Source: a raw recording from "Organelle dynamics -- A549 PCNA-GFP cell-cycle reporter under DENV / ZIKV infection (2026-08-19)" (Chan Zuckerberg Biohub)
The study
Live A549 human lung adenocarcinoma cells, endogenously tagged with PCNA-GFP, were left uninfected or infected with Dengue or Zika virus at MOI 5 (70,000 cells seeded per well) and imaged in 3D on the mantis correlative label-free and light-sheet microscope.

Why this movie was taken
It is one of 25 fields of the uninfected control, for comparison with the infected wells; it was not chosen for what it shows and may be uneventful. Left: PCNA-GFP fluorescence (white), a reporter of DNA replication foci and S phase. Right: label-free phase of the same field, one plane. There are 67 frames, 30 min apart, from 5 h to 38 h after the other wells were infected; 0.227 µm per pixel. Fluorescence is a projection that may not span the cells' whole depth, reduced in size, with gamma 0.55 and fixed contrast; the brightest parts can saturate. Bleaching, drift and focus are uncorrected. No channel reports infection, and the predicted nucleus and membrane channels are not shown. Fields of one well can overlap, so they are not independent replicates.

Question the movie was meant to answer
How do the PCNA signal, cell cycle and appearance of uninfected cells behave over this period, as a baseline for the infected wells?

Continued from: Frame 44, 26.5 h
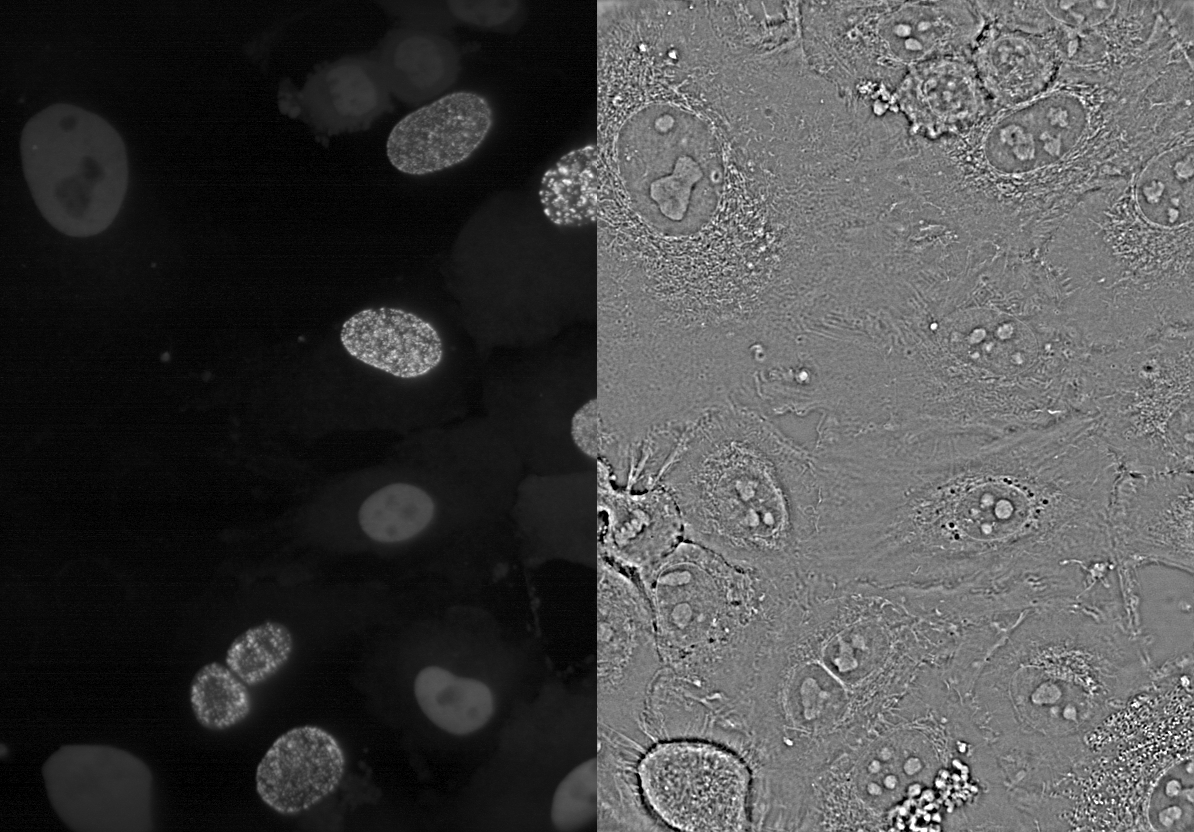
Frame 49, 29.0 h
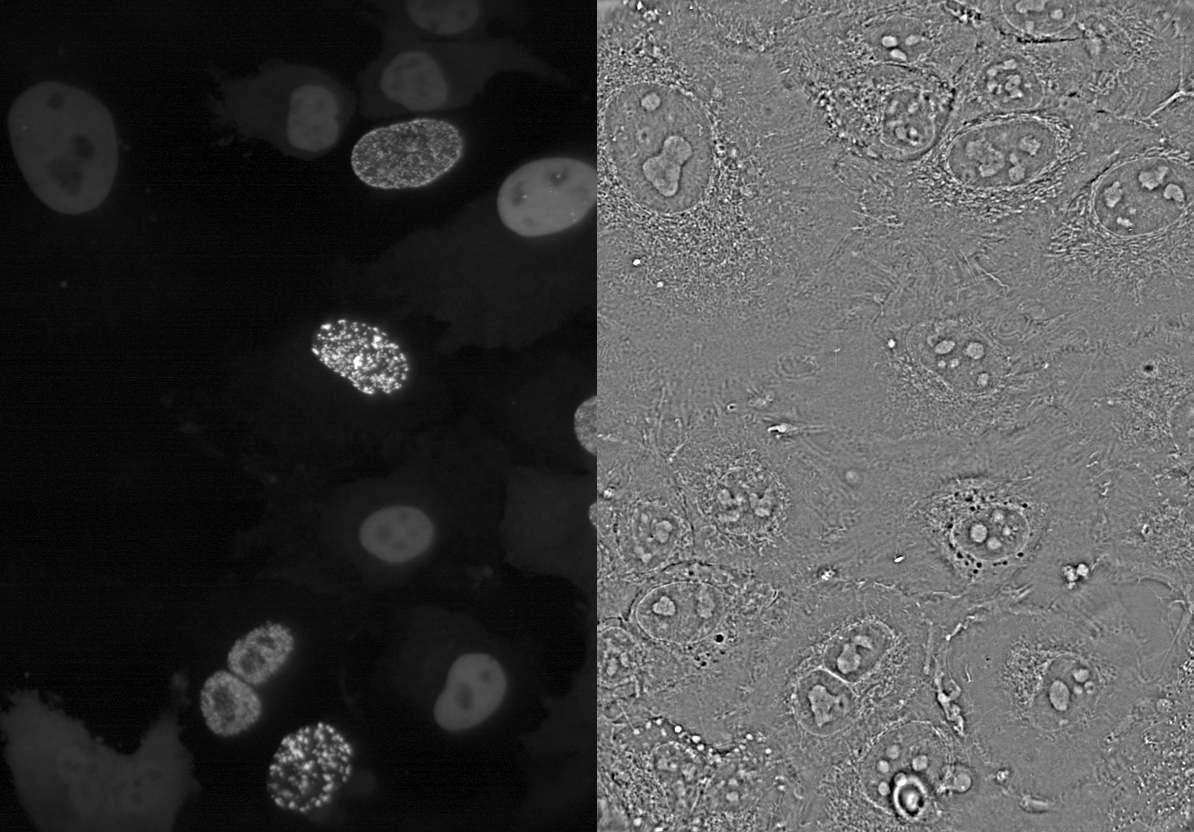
The control cells keep cycling, with three finishing or nearing the end of S phase and one dividing. The right-edge cell's late clusters thin out at 27.5 h and are gone by 28.0 h, leaving bright diffuse PCNA with only a few faint specks, so it is now in G2. It began replicating at 12.0 h, giving an S phase of about 16 h. The elongated cell's foci coarsen steadily from 27.5 h. The lower cell beside the paired nuclei reaches the same late pattern by 29.0 h. These two have already spent about 15 h in S. The large-nucleolus cell remains finely speckled with some rim foci, suggesting mid S; the paired nuclei also keep replicating.

The lower-left cell was indeed in mitosis: it cleaves into two blebbing daughters by 27.5 h, which re-spread by 28.5 h. Their nuclei are still faint, probably because PCNA import is just resuming. The top-edge cell's daughters have clearer G1 nuclei.

The rounded unlabelled cell flattened by 27.0 h, favouring mitosis over death. The weakly labelled blebbing cell beside the lower S-phase cell condenses into a compact body, favouring death.

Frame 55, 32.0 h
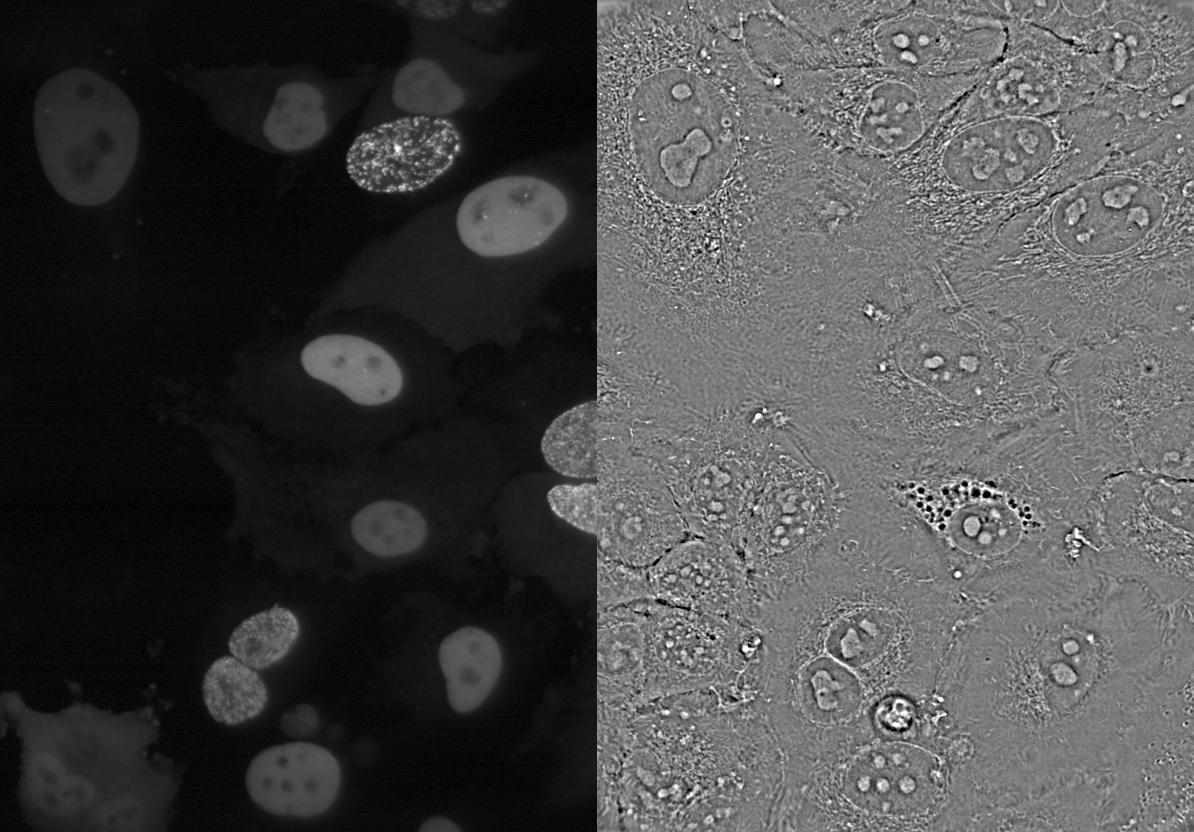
Two more control cells finish S phase and enter G2. The lower cell beside the paired nuclei keeps only a few PCNA clusters at 29.5 h and is diffuse by 30.0 h. The elongated cell goes from large clusters at 30.0 h to a few spots at 30.5 h and an even pool by 31.0 h. Their S phases lasted about 15.5 and 17 h, close to the right-edge cell's 16 h; HeLa cells took about 7 h by a comparable PCNA readout (PMC3447815), so replication here is slow. The large-nucleolus cell's foci coarsen after more than 16 h, suggesting later S. The right-edge cell remains undivided 4 h after S. Two neighbouring nuclei at the top margin, diffuse at 31.0 h, turn granular at 31.5-32.0 h as they enter S.

Two unlabelled cluster cells divide in succession, rounding on retraction fibres and forming daughters at 31.0 and 31.5 h that quickly re-spread. They show no PCNA-GFP even when rounded, favouring absent or very low tag expression.

The formerly isolated cell, below the elongated one, enlarges its perinuclear droplets, probably fluid vacuoles, though lipid is possible. Zika is known to cause vacuolation (PMC7508361), so vacuoles alone would not identify infection.

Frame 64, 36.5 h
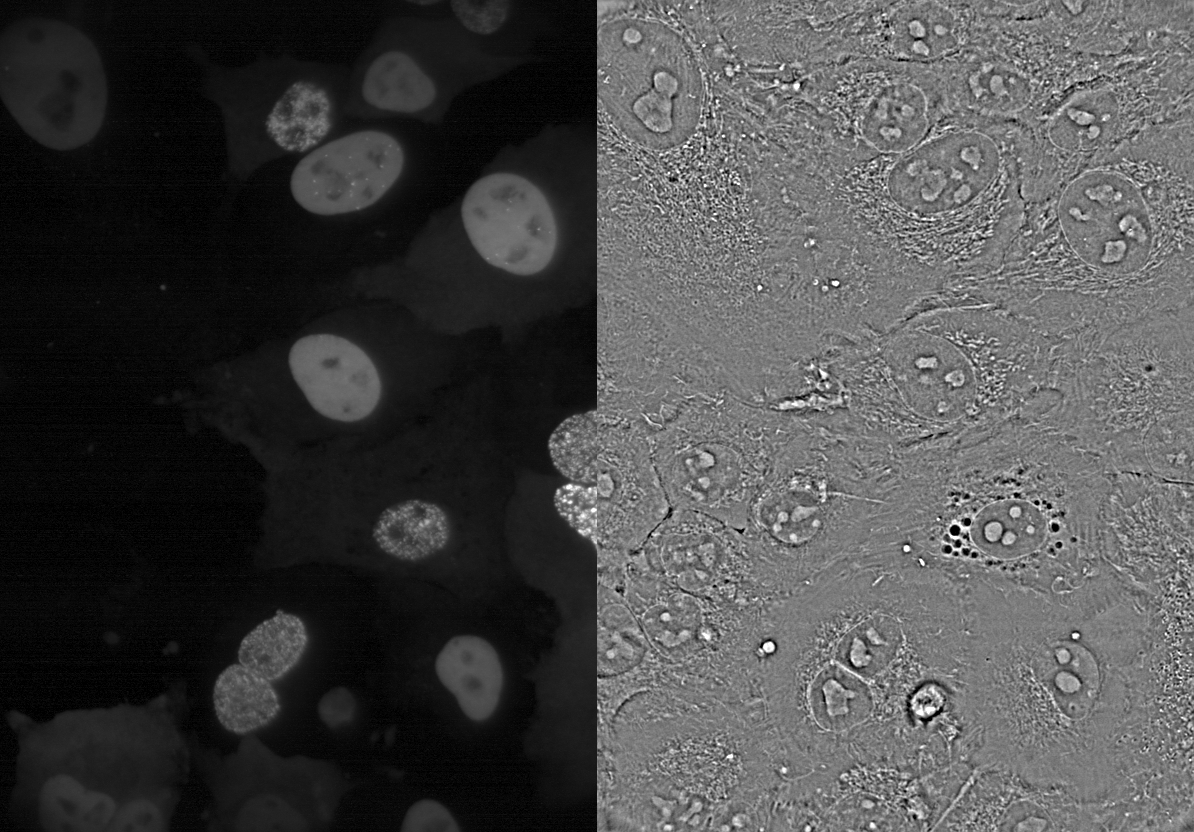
Two cells enter S phase as the large-nucleolus cell leaves it. That cell's PCNA foci are sparse, bright clusters by 33.5 h, shrink to rim and perinucleolar spots at 34.0 h, and are reduced to fine specks by 34.5 h. Its S phase lasted about 19.5 h, the longest followed here. Beside it, a small tapered cell, one of the top-edge cell's daughters, is diffuse at 34.0 h, slightly uneven at 34.5 h and full of foci by 35.0 h. Its G1 therefore lasted about 8.5 h, against 13 h for the paired nuclei, which are still replicating; its sister is still diffuse.

The vacuolated cell turns granular at 36.0 h and has clear foci at 36.5 h, so its vacuoles, now ringing the nucleus, do not block S-phase entry.

The lower cell beside the pair slips toward the field margin and rounds there at 34.5 h with PCNA spread through it, blebs at 35.0 h and re-spreads by 35.5 h around a faint nucleus that is clearer by 36.5 h. This fits mitosis about 4.5 h after S, though the edge hides any sister. The right-edge and elongated cells remain undivided more than 8 h and about 5.5 h after S; a G2 delay is possible.

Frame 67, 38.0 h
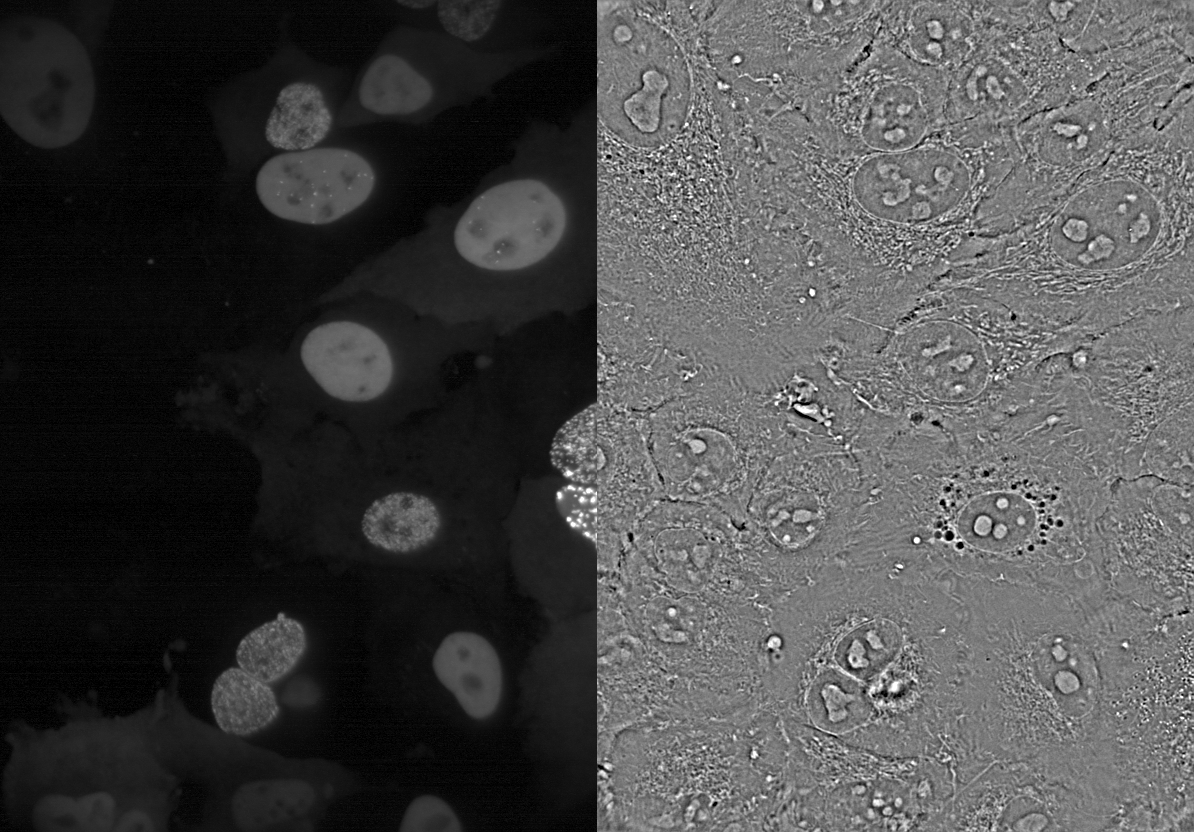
The two newest S-phase cells extend replication through their nuclei: the small tapered cell and the vacuolated cell go from patchy PCNA clusters to dense, fine foci, as the elongated cell did early in S. Of the two replicating nuclei at the right edge, the lower reaches late S with coarse, bright clusters and the upper, in S since about 22-23 h, coarsens too. The paired nuclei still replicate after about 11.5 h.

The large-nucleolus cell keeps scattered PCNA specks through 38.0 h, so the exact end of its S phase is uncertain. The undivided right-edge cell has similar specks 10 h after its main foci vanished. Unfinished replication or DNA repair could explain them and delay mitosis, but the elongated cell also remains undivided, with few or no specks.

The compact, probably dead body comes to lie against the paired nuclei's cytoplasm; engulfment is possible but unproven. The very large cell never replicates visibly in 33 h, and its nucleus is now dimmer than its neighbours'. Falling PCNA is known to mark cell-cycle exit (PMC5464964), so lasting arrest is likely, though focus or bleaching could contribute. Uninfected cells thus set a broad baseline: complete S phases of about 15.5-19.5 h and G2 from about 2 h to 10 h or more.

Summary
These uninfected A549 cells cycled asynchronously, and PCNA-GFP marked S phase as the clamp moved between a diffuse nuclear pool and replication foci. Fine foci coarsened into late clusters, then dispersed as the clamps were probably unloaded. At mitosis PCNA spread through the rounded cell, then returned to the re-formed nuclei.

The two cells replicating at 5.0 h finished by 8.5-9.0 h. One rounded up at 11.0 h and formed two daughters by 12.0 h; the other rounded up at 12.0 h and left two adjoining nuclei that began replicating together by 26.0-26.5 h. Four cells were seen through a whole S phase: the right-edge cell (12.0-28.0 h), the elongated cell (13.5-31 h), the lower cell (14.5-30.0 h) and the large-nucleolus cell (15.0-34.5 h). The uppermost cell began S at 10.0-10.5 h but left the field still replicating. The top-edge cell, in S when it came into view at 13.0 h, finished by 22.5 h and divided at 25.5-26.0 h; one daughter re-entered S by 35.0 h. The formerly isolated, later vacuolated cell began replicating only at 36.0-36.5 h. The very large cell showed no foci in 33 h. Meanwhile migration, spreading and division closed most of the open substrate.

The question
The movie answers partly. Uninfected cells entered S, completed it and divided throughout, with complete S phases of about 15.5-19.5 h. G2 lasted about 2-3 h in four cells and 4.5 h in the lower cell, if its rounding was mitosis, but about 7 h and 10 h without division in two others. G1 was about 8.5 h in one daughter, 13 h in the pair and over 20 h in the lower-margin cell, if that cell did exit mitosis. The clearest evidence is the top-edge cell and its daughters (21.0-35.0 h), the first division (11.0-12.0 h) and the late foci at 29.0 h. In appearance, the controls included vacuolation, blebbing at division and one probable death. This is one field with few labelled cells, some lost at its edges; imaging stress is untested, and no infected wells are compared here.

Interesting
1. *Slow S phase and residual specks.* S phase here is about twice the 7 h reported for HeLa with a PCNA marker (PMC3447815). Two large nuclei keep sparse specks at 38.0 h, one of them undivided 10 h after its main foci vanished. Light dose, the tag or the cell line could slow replication, and unfinished replication or repair may delay mitosis. The timings and specks are clear, the cause uncertain. EdU, RPA and γH2AX staining, plus a lower light dose, would test this.

2. *Possible binucleate pair.* The paired nuclei re-formed inside one blebbing outline while another PCNA-containing body split off beside them, then stayed pressed together, entered S together and remained in S about 11.5 h later. Irregular or failed cytokinesis fits this at least as well as separate sisters, and could be one route to polyploid cells like the very large one. The unshown membrane channel and DNA-content measurements would decide.

3. *Vacuoles without infection.* The vacuolated cell has a few droplets at 23.5 h and a dense perinuclear ring by 38.0 h, yet enters S. Stress, macropinocytosis or lipid storage could explain them. I am confident of the accumulation, not of its contents. Two other fields of this well show no comparable cell at 38.0 h, so it may be uncommon. Lipid dye, LAMP1 labelling and dextran uptake would distinguish the contents, and counts across control fields would give its frequency.

